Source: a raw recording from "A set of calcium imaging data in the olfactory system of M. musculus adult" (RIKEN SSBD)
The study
The authors use in vivo two-photon GCaMP imaging of the adult mouse olfactory system (sensory neurons, their axon terminals in glomeruli, and mitral/tufted cells) to compare activity during nasal airflow and during odors.

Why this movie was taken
It is one of a series of short scans of the dorsal olfactory bulb, collected to record ongoing activity. It shows mitral/tufted cell dendrites in glomeruli of an anesthetized mouse, with GCaMP3 (brighter when calcium rises). No odor is listed; sniff times and airflow condition are unknown. Both panels show the same 509 x 56 µm strip (0.66 µm per pixel, enlarged 3x). Top, gray: lightly smoothed fluorescence, fixed contrast. Bottom: dF/F against the whole-movie mean, blurred by 5 µm: black no change, red +12%, yellow +32%, white +60% or more, blue -10%, cyan -20%. 120 frames, 0.061 s apart, 0.0 to 7.3 s. There is no independent baseline period; the detector offset is not subtracted, and motion and bleaching are uncorrected, so drift or noise can also appear as color. No glomerulus is labeled.

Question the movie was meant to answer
With no odor listed, does mitral/tufted dendrite calcium change over these seconds, and if so where and with what time pattern?

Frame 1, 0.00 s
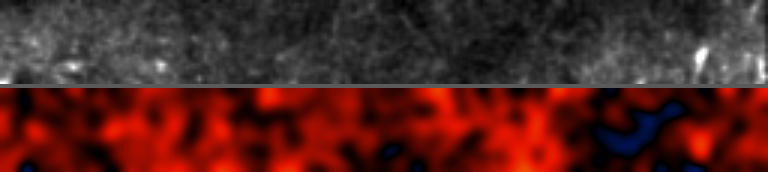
Mitral and tufted cells, the bulb's output neurons, send apical dendrites into glomeruli, where their tufts receive glutamate from sensory axons that mostly express the same odorant receptor. Periglomerular and short-axon cells inhibit or gate that input, and the tufts also excite one another through released glutamate and gap junctions. Depolarization and back-propagating spikes let calcium into the tuft, where GCaMP3 reports it with a lag and a decay constant near 150 ms from high calcium; it blunts breath-by-breath signals in the bulb but does not erase them (PMC4429559). In other work, sensory neurons also respond to the mechanical force of airflow (PMC8007577), and anesthetized rodents breathe at 2-4 Hz (PMC7378796), so a tuft can follow breathing without added odor. This scan asks whether tuft calcium fluctuates with no odor listed, and whether glomeruli do so together or separately.

At the start, the dendrites form a dim, felt-like neuropil with a few brighter spots and short processes, probably thicker dendrites or cell bodies with more indicator. Most of the strip averages 5-8% above its own movie mean, and the bright process about 14%, but one patch of dendrites some 75 µm wide beside that process sits close to its mean. The widespread elevation could be shared calcium activity or fluorescence not yet bleached; one frame cannot separate these, and fine mottling is probably noise.

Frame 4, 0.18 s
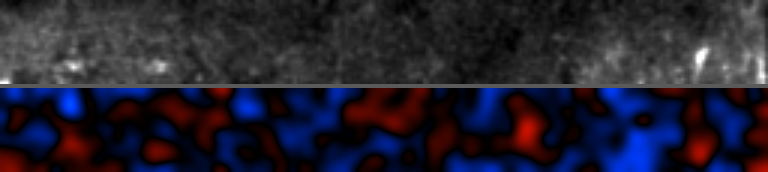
The mitral/tufted dendrites lose their shared elevation, but not at the same moment. Neuropil toward the far end from the bright process drops from about 6% to 3% above its mean by 0.06 s, while the middle and the stretch flanking the patch still hold 6-7%; those then fall to their means by 0.18 s. Calcium clearing after a common input, perhaps one breath of airflow, would fit if glomeruli receive it at slightly different times. A fall over about 0.12 s is brief but possible for a few-percent GCaMP3 signal. A start-of-scan loss, such as fast bleaching, dark-state entry or a change in light level, could add to it, though none of these predicts that one region should lead. The bright process also falls, from about 14% to 6% above its mean.

The dendrites of the patch beside that process move from near their mean to about 3% below on average, and this low level holds across the last two frames. Whether that is a calcium change or drift cannot yet be told. The smaller mottles rearrange from frame to frame, as noise would.

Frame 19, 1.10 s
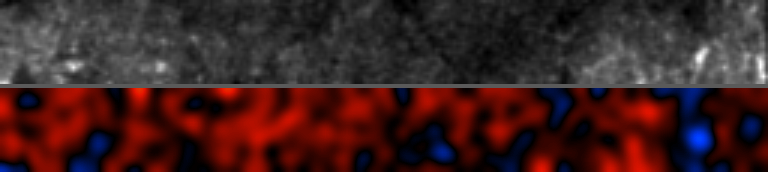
The mitral/tufted dendrites across most of the strip rise and fall in a repeating rhythm, three times in this interval and about 0.37 s apart. Anesthetized mice breathe at about this rate, so breath-driven sensory input is the likely cause, although respiration was not recorded. The far-end neuropil is high at 0.31, 0.68 and 0.98-1.04 s, while the middle peaks about a frame later, at 0.37, 0.74 and 1.10 s. At 0.98 s the raised far end stops where resting brightness also steps down, and the same line bounded it at 0.31 s. A border fixed in the tissue suits the edge between neighbouring glomeruli, each with its own timing, better than a change in light. GCaMP3 need not clear fully within a cycle: the swings are only a few percent. Bleaching cannot explain the repeated recovery.

The dendrites beside the bright process behave differently. Their patch stays between about 4% below and 1% above its mean, then steps to about 4% above at 1.10 s, a possible local calcium rise. The process declines slowly from about 6% above to 8-9% below its mean, which spiking ending or a focus drift could produce.

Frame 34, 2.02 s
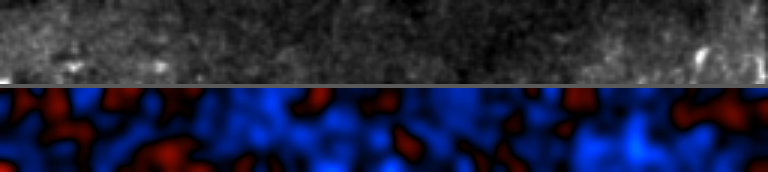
The mitral/tufted dendrites beside the bright process most likely go through a discrete calcium transient. Their patch, about 60-75 µm wide and so plausibly one glomerulus or part of one, rises to about 4% above its mean by 1.10 s, dips toward the mean at 1.23 s, peaks near 7% at 1.41 s and still holds about 4% at 1.60 s, when surrounding neuropil is below its own mean. It falls through 3% at 1.72 s to about 4% below by 1.96-2.02 s, a decline over several hundred milliseconds that suits GCaMP3. A burst of sensory input to one glomerulus would fit, with recurrent tuft excitation perhaps prolonging it across more than one breath.

The process stays below its mean throughout, lowest near the patch's peak and partly recovered at the end, so a slow focus shift remains possible, though it would less readily produce such a broad patch.

Elsewhere, the dendrites keep their faster rhythm: the middle is high at 1.41-1.47 and 1.84-1.90 s. Because these swings repeat at the earlier interval, breath-driven calcium explains them better than random motion or light. The patch does not reverse with each of them, so its tufts respond on a slower time course.

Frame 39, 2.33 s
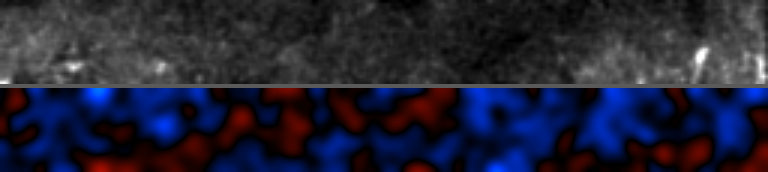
The mitral/tufted dendrites beside the bright process stay in a low-calcium state after their probable transient. Their patch averages about 4-6% below its mean from 2.02 to 2.15 s, then drifts to about 2% below by 2.33 s. This resembles the level before the rise, so calcium has probably returned to rest rather than been driven down by inhibition. The adjoining process climbs steadily, from about 7% below to 3% above its mean, so a slow focus change remains possible.

Elsewhere, one cycle of the rhythm passes through the neuropil in sequence. The far end is about 3% up at 2.09 s while the middle is still low, the middle peaks near 4% at 2.21 s, and all are around or below their means by 2.33 s. The 2.09 s boundary lies at the same tissue position as before, as expected if neighbouring glomeruli follow the same breath with different delays. Excitation creeping from one glomerulus to the next is less likely, because the stretch flanking the patch, farther along, is already raised when the middle is. The patch stays low throughout, which supports a separate signal there and argues against a light change common to the whole strip.

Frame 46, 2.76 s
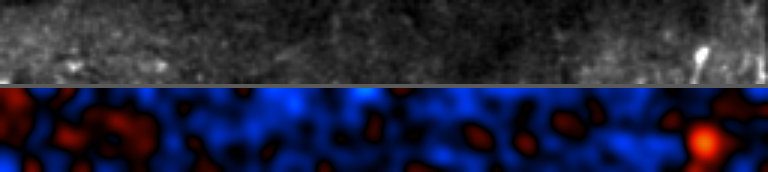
The mitral/tufted dendrites beside the bright process brighten again, briefly. Their patch steps from about 2% below its mean to nearly 4% above at 2.39-2.46 s, mostly on the side nearest the process, and is below its mean again by 2.58 s. This comes about 1 s after the 1.41 s peak and could be a second, weaker input to that glomerulus, though it lasts only three frames.

The bright process, probably a thick mitral/tufted dendrite or a cell body, now becomes a candidate for activity of its own. It rises from about 3% to 12-14% above its mean by 2.52-2.64 s and about 20% by 2.70-2.76 s, while neuropil over most of the strip falls below its mean. A rise held in one structure is neither flicker nor a shared light change and could report spikes or strong synaptic drive in a single cell. A small, bright object also gains signal if focus shifts, so cell-specific calcium is probable but unproven. For the first part of this climb the patch was raised too, so the two are not simple opposites.

The middle neuropil rises again at 2.52-2.58 s, on schedule for the rhythm, and ends at its usual border.

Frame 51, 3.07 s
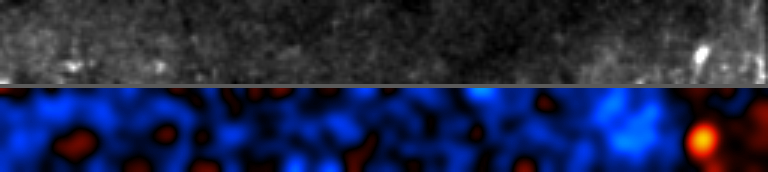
The bright process, probably one thick mitral/tufted dendrite or cell body, keeps gaining signal. It dips to about 13% at 2.82 s, then climbs in each frame to about 26% above its mean by 3.07 s, and about 30% at its core. It was still below its mean at 2.1 s, so this is a ramp of about a second, longer than GCaMP3 needs to peak after one brief burst. Continued or repeated spiking, with calcium summing between bursts, would fit. The process shows no obvious sideways shift, but a slow change in focus would look much the same.

The neighbouring dendritic patch stays low and averages about 7% below its mean at 3.07 s. Periglomerular inhibition could hold it down, but most of the strip is also low then, and the patch was nearly this low before, so rest is enough to explain it.

The middle neuropil rises at 2.88-2.95 s and the flanking stretch at 2.88 s, then both fall to about 3% below their means by 3.01-3.07 s. This is another peak and trough of the same rhythm, about 0.36 s after the last, so these dendrites are probably still following breathing while the patch does not.

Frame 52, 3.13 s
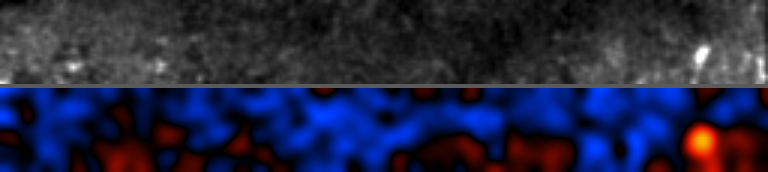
The bright process, probably a thick mitral/tufted dendrite or a cell body, still holds high calcium if its ramp is real. It remains about 25% above its mean, with no real change from 3.07 s, and one frame cannot show whether spiking has stopped. GCaMP3's decay would keep the signal up for a while either way.

The neighbouring dendritic patch moves from about 7% to 5% below its mean and becomes uneven. This is too small and brief to count as renewed input to that glomerulus; its dendrites most likely remain at rest, and the slightly deeper low at 3.07 s was probably noise rather than inhibition.

The middle and flanking dendrites are at the trough of their rhythm, about 1-4% below their means on average, but already weakly raised along one long side of the strip. The scan lines probably run along the strip, so the side recorded last in each frame would show the next rise first. A single frame cannot prove this, and noise could contribute.

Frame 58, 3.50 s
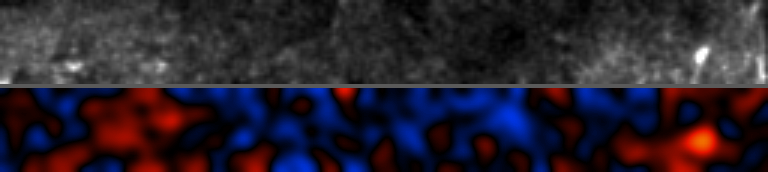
The bright process, probably a thick mitral/tufted dendrite or a cell body, moves from a ramp to a plateau. It stays about 20-25% above its mean through 3.44 s and is only slightly lower at 3.50 s, so it has been elevated for almost a second. Repeated spiking could sustain this, and GCaMP3's decay could carry part of it, but a lasting focus shift still could too.

The neighbouring dendrites average 3-4% below their mean until 3.38 s, 2% below at 3.44 s, and reach it at 3.50 s, with the side nearest the process slightly above. This may begin another input to that glomerulus, but one frame cannot establish it. If it lasts, patch and process would be high together, weakening a focus explanation built on opposite changes.

The rhythm elsewhere continues. The neuropil flanking the patch peaks first, near 5% at 3.25 s; the middle peaks with a slight delay, near 3% at 3.25-3.32 s; and both are below their means by 3.38-3.44 s. Airflow-timed input reaching neighbouring glomeruli at slightly different moments would give this order. The patch does not join.

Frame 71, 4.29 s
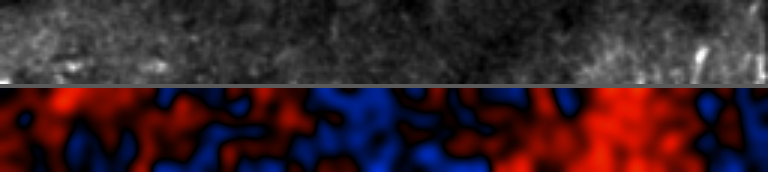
The mitral/tufted dendrites beside the bright process begin a strong calcium rise. Their patch hovers within about 2% of its mean from 3.50 to 4.17 s, so the partial brightening at 3.50 s was not the start. It then climbs to about 5% above at 4.24 s and 8-9% at 4.29 s across roughly 75-80 µm. This area overlaps the brighter neuropil, as expected if one glomerulus were receiving renewed sensory input; persistence is not yet shown. The far-end neuropil is also about 3% up at 4.29 s, but that is its own turn in the rhythm, while the middle is still below its mean then.

The process loses its plateau unevenly, from about 19% above its mean at 3.50 s to 10-17% at 3.62-3.75 s, about 5% near 4.0 s and just below its mean by 4.24-4.29 s. Spiking could have stopped and calcium cleared, but a decline this slow would need activity to taper; slow focus drift is the alternative. Its rounder outline when bright follows largely from its core saturating the display, so shape does not decide between these.

The middle rises at 3.56-3.62 and 3.99-4.05 s keep the rhythm, though they are weak.

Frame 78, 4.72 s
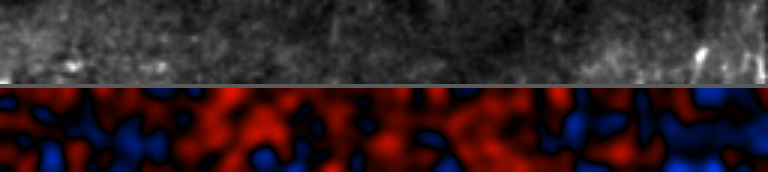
The mitral/tufted dendrites beside the bright process complete the clearest calcium transient so far. Their patch, about 75 µm wide, averages 12-13% above its mean at 4.36-4.48 s, with parts near 20%, then falls smoothly through 10% at 4.54 s and 7% at 4.61 s to its mean by 4.72 s. The decline takes about 0.25 s, plausible for GCaMP3 once input stops. Its borders match the brighter neuropil, as expected if the tufts of one glomerulus share sensory input and excite one another.

At 4.42-4.54 s other neuropil lies near or below its mean, so this rise was not shared light. The process stays within a few percent of its mean while the patch rises and falls, which weakens the focus explanation here.

The patch has now peaked near 1.41, 2.46 and 4.42 s. These gaps of about 1 and 2 s are much longer than the rhythm elsewhere, so this glomerulus does not fire a transient with each breath; three events cannot establish a slower rhythm.

The remaining neuropil rises in its usual turn, the far end at 4.61-4.67 s and the middle at 4.72 s.

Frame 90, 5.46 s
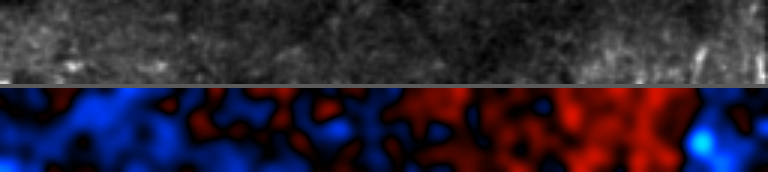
The mitral/tufted dendrites beside the bright process end their large transient and may be starting another calcium rise. Their patch averages about 5% below its mean at 4.97 s, stays within 2% of it from 5.03 to 5.34 s, then rises to about 4% at 5.40 s and 6% at 5.46 s. Renewed sensory input to that glomerulus would fit, about 1 s after the last peak. At 5.40 s the flanking neuropil is also at a rhythmic peak, so the first part of this rise is not unique to the patch; persistence would separate them.

The process, probably a thick dendrite or cell body, sinks to about 17% below its mean by 5.46 s. It has been falling for more than 2 s since its plateau, far slower than GCaMP3 decay alone, so either its activity has tapered gradually or focus has drifted. It is again lowest while the patch rises, which keeps focus in play.

The rhythm persists most clearly in the flanking neuropil, with peaks near 4% at 5.03-5.10 and 5.40 s, and more weakly in the middle, while the far end barely follows. Breath-driven input therefore seems to vary in strength between glomeruli and from cycle to cycle.

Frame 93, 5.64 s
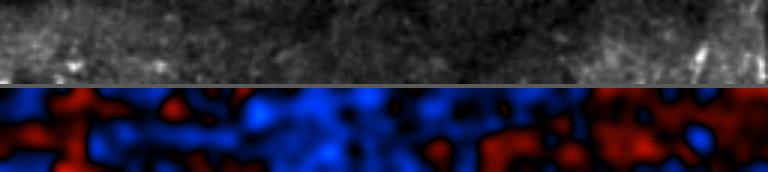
The mitral/tufted dendrites beside the bright process probably do go through another calcium rise, smaller and shorter than the large transient. Their patch peaks at about 8-9% above its mean at 5.52 s and still averages 5% at 5.58 s over some 60 µm, even as the middle neuropil falls to 4% below its mean. That local persistence supports renewed input to one glomerulus rather than shared light. By 5.64 s the patch has weakened to about 2%, so calcium is clearing; the whole rise has lasted only about 0.3 s.

The process, probably a thick dendrite or cell body, recovers from about 17% to 7% below its mean, beginning while the patch is still climbing. The two are therefore not exact opposites here, but a focus shift could still contribute to both.

The middle and flanking dendrites are in a trough of their rhythm at 5.58-5.64 s. A low phase this regular needs no inhibition: calcium simply falls between one breath-timed input and the next.

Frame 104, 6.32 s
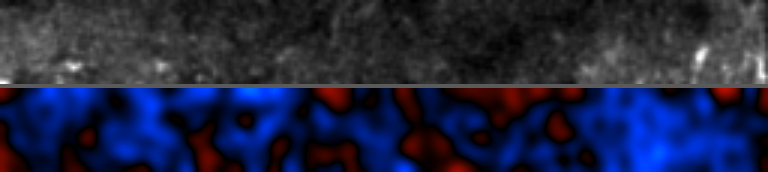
The mitral/tufted dendrites beside the bright process return to rest. Their patch crosses below its mean by 5.77 s, averages about 5-6% below by 6.01-6.08 s, and remains low through 6.32 s. This is slow enough for GCaMP3 clearance after input stops. The level matches the lows between earlier rises, so rest explains it without extra inhibition.

The process, probably a thick dendrite or cell body, stays about 5-12% below its mean and does not brighten as the patch dims. This departs from their earlier opposite pairing, so focus shift alone explains this decline less well.

Elsewhere, the dendrites give one of the clearest views of their sequence. At 5.71 s the far end is about 5% up while the middle is still 3% down, the two meeting at the usual border; at 5.77-5.89 s the middle is up 3-4% and the far end has faded. The flanking neuropil and the middle rise together to 4-5% at 6.14-6.20 s, with the far end barely following. Two glomeruli driven at the same rate but at different phases would produce this, as reported for sniff-locked bulb neurons without odor (PMC7378796). The patch stays low through both cycles, so a whole-strip light change is unlikely.

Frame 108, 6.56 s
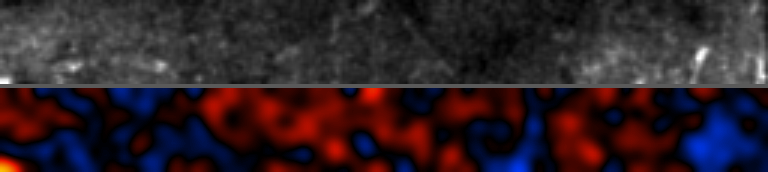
The mitral/tufted dendrites beside the bright process leave their low-calcium state. Their patch averages about 5% below its mean through 6.38 s, reaches it at 6.44 s and is 2-3% above by 6.50-6.56 s, about 1 s after its previous peak. This could be another, weak input to that glomerulus, but the rise is no larger than the rhythm elsewhere, so it is not established.

The other dendrites run through one more rhythmic cycle: the far end is up about 4% at 6.44 s behind its fixed border, the flanking neuropil peaks near 3% at 6.50 s, and the middle near 3% at 6.56 s. The order is the same as in earlier cycles, as airflow-timed input with a set delay for each glomerulus would give. The process stays about 8-9% below its mean as the patch rises, so it adds little evidence for focus shift.

A bright structure at the far-end corner, perhaps a cell body or thick dendrite, is a new candidate for activity. It climbs from about 5% above its mean at 6.32 s to about 30% by 6.44-6.50 s and is still near 27% at 6.56 s, outlasting the neuropil rise around it. Spiking in one cell would fit, but the field edge cuts through it, so slight tissue movement could bring more of it into view.

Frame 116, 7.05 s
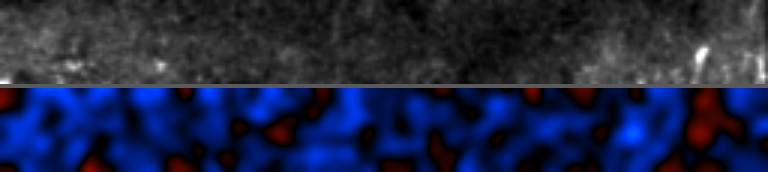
The bright structure at the far-end corner, perhaps a cell body or thick dendrite, probably goes through a calcium transient of its own. It stays about 30% above its mean through 6.81 s while nearby neuropil mostly lies at or below its mean, then declines through 25% at 6.87 s and 12% at 6.94 s to about 2% by 7.05 s. About half a second of elevation and a graded fall suit brief spiking reported by GCaMP3. The field edge still cuts through the structure, so movement into and out of view remains possible.

The dendrites beside the bright process do not establish another full input. Their patch wavers between 0 and 3% above its mean until 6.94 s and is about 3% below by 7.05 s. The process climbs meanwhile from about 8% below its mean to 3% above.

The rhythm continues in the flanking neuropil, which reaches about 6% at 6.87 s, its strongest peak since the first frames, with the middle following weakly at 6.94 s. By 7.05 s all these dendrites are in a trough, 2-4% below their means, so the broad low at that moment is most likely the quiet phase between breath-timed inputs.

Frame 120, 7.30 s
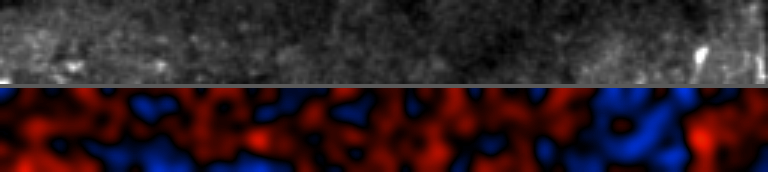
The mitral/tufted dendrites beside the bright process end the scan at rest. Their patch averages 2-4% below its mean through 7.30 s even as most other neuropil rises above its own mean, so its low level is not shared light. The process rises from its mean at 7.12 s to about 12% above by 7.24-7.30 s. New spiking is possible, but the scan ends too soon to tell, and focus shift stays open.

The other dendrites begin a last rhythmic cycle in the usual order: the far end rises first, from 7.18 s, the flanking neuropil by 7.24 s, and the middle last, by 7.30 s. Because the far end leads, the flanking stretch beyond the middle follows, and the middle itself comes last, excitation is not simply spreading along the bulb; separate glomeruli with their own delays fit better.

Overall, this scan supports two kinds of calcium change. Most of the strip oscillates at about 2.8 cycles per second, probably with breathing, in territories with fixed borders and fixed delays. One patch instead shows slower rises, peaking near 1.4, 2.5, 4.4 and 5.5 s with a weak one near 6.5 s, and two bright structures are separate candidates.

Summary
Mitral and tufted cells collect sensory-axon input in their glomerular tufts, where local interneurons restrain it and tuft-to-tuft coupling can prolong it. Depolarization and spikes admit calcium, which GCaMP3 reports with some delay. Here, most of the dendrites oscillate at about 2.8 cycles per second for the whole scan, by about 2-3% either side of their movie mean. At least three territories, roughly 100-155 µm long, do so with fixed borders and fixed delays: the far end leads, the stretch flanking the patch follows by about 50 ms, and the middle by about 90 ms. Dendrites in a fourth patch, about 75 µm wide and plausibly one glomerulus, show little of this rhythm. They instead rise slowly, by about 7% at 1.4 s, 4% at 2.4 s, 13% at 4.4 s and 8% at 5.5 s, with a weak rise near 6.5 s, returning to 3-7% below their mean between most of these. A neighbouring bright process, probably a thick dendrite or cell body, climbs from 2.1 s to about 26% at 3.1 s, holds to 3.5 s, then sinks until 5.5 s. A bright structure at the far-end corner rises about 30% at 6.4-6.8 s.

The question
Yes, probably: dendritic calcium changes with no odor listed, in two time patterns. The first is a rhythm of 0.36 s period over most of the strip. It falls within the 2-4 Hz breathing range of anesthetized rodents, and bulb neurons lock to sniffing without odor in other work (PMC7378796); GCaMP3 is slow but still carries power at the breathing frequency (PMC4429559). A light change or tissue movement is less likely, because adjoining territories keep different delays, their borders stay fixed, scan lines appear to run along the strip rather than across it, and sideways movement at this rate is only about 0.04 µm, including around the patch that barely follows. Two other scans of the series show the same kind of rhythm, also limited to parts of the strip. Respiration was not recorded, so locking to breathing is inferred. The second pattern is the patch's slower, uneven rises, about 1 s or 2 s apart, too few to prove a rhythm. Uncorrected focus changes and a mean that includes the events leave the events in the single bright structures the least secure.

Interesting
First, neighbouring territories share one rhythm but differ in phase by up to a quarter cycle. Receptor-specific sensitivity to airflow or glomerulus-specific inhibition could set each delay. Confidence in the rhythm and delays is high, in breathing as the cause moderate to high, and in the source of the delays low. Recording respiration, then blocking the naris or delivering paced airflow, would test the drive; local GABA-receptor block would test inhibition.

Second, one patch scarcely follows the rhythm but rises alone every second or two. Its sensory axons may respond weakly to airflow, while spontaneous input and recurrent tuft excitation occasionally ignite the whole glomerulus. Confidence is moderate. Imaging sensory terminals and tufts together, with glutamate-receptor block, would separate these sources.

Third, the process changes over seconds and is often low when the patch is high, but the pairing is loose: the patch also rises while the process climbs at 2.4 s, and the process barely moves during the largest patch transient. Its outline does not vary reliably with brightness, so shape does not settle focus shift against activity. The far-end structure's half-second rise could be one cell spiking, but the field edge cuts through it. Confidence in either as single-cell activity is low to moderate. A calcium-insensitive red marker, volumetric imaging and a recentred field would test this.

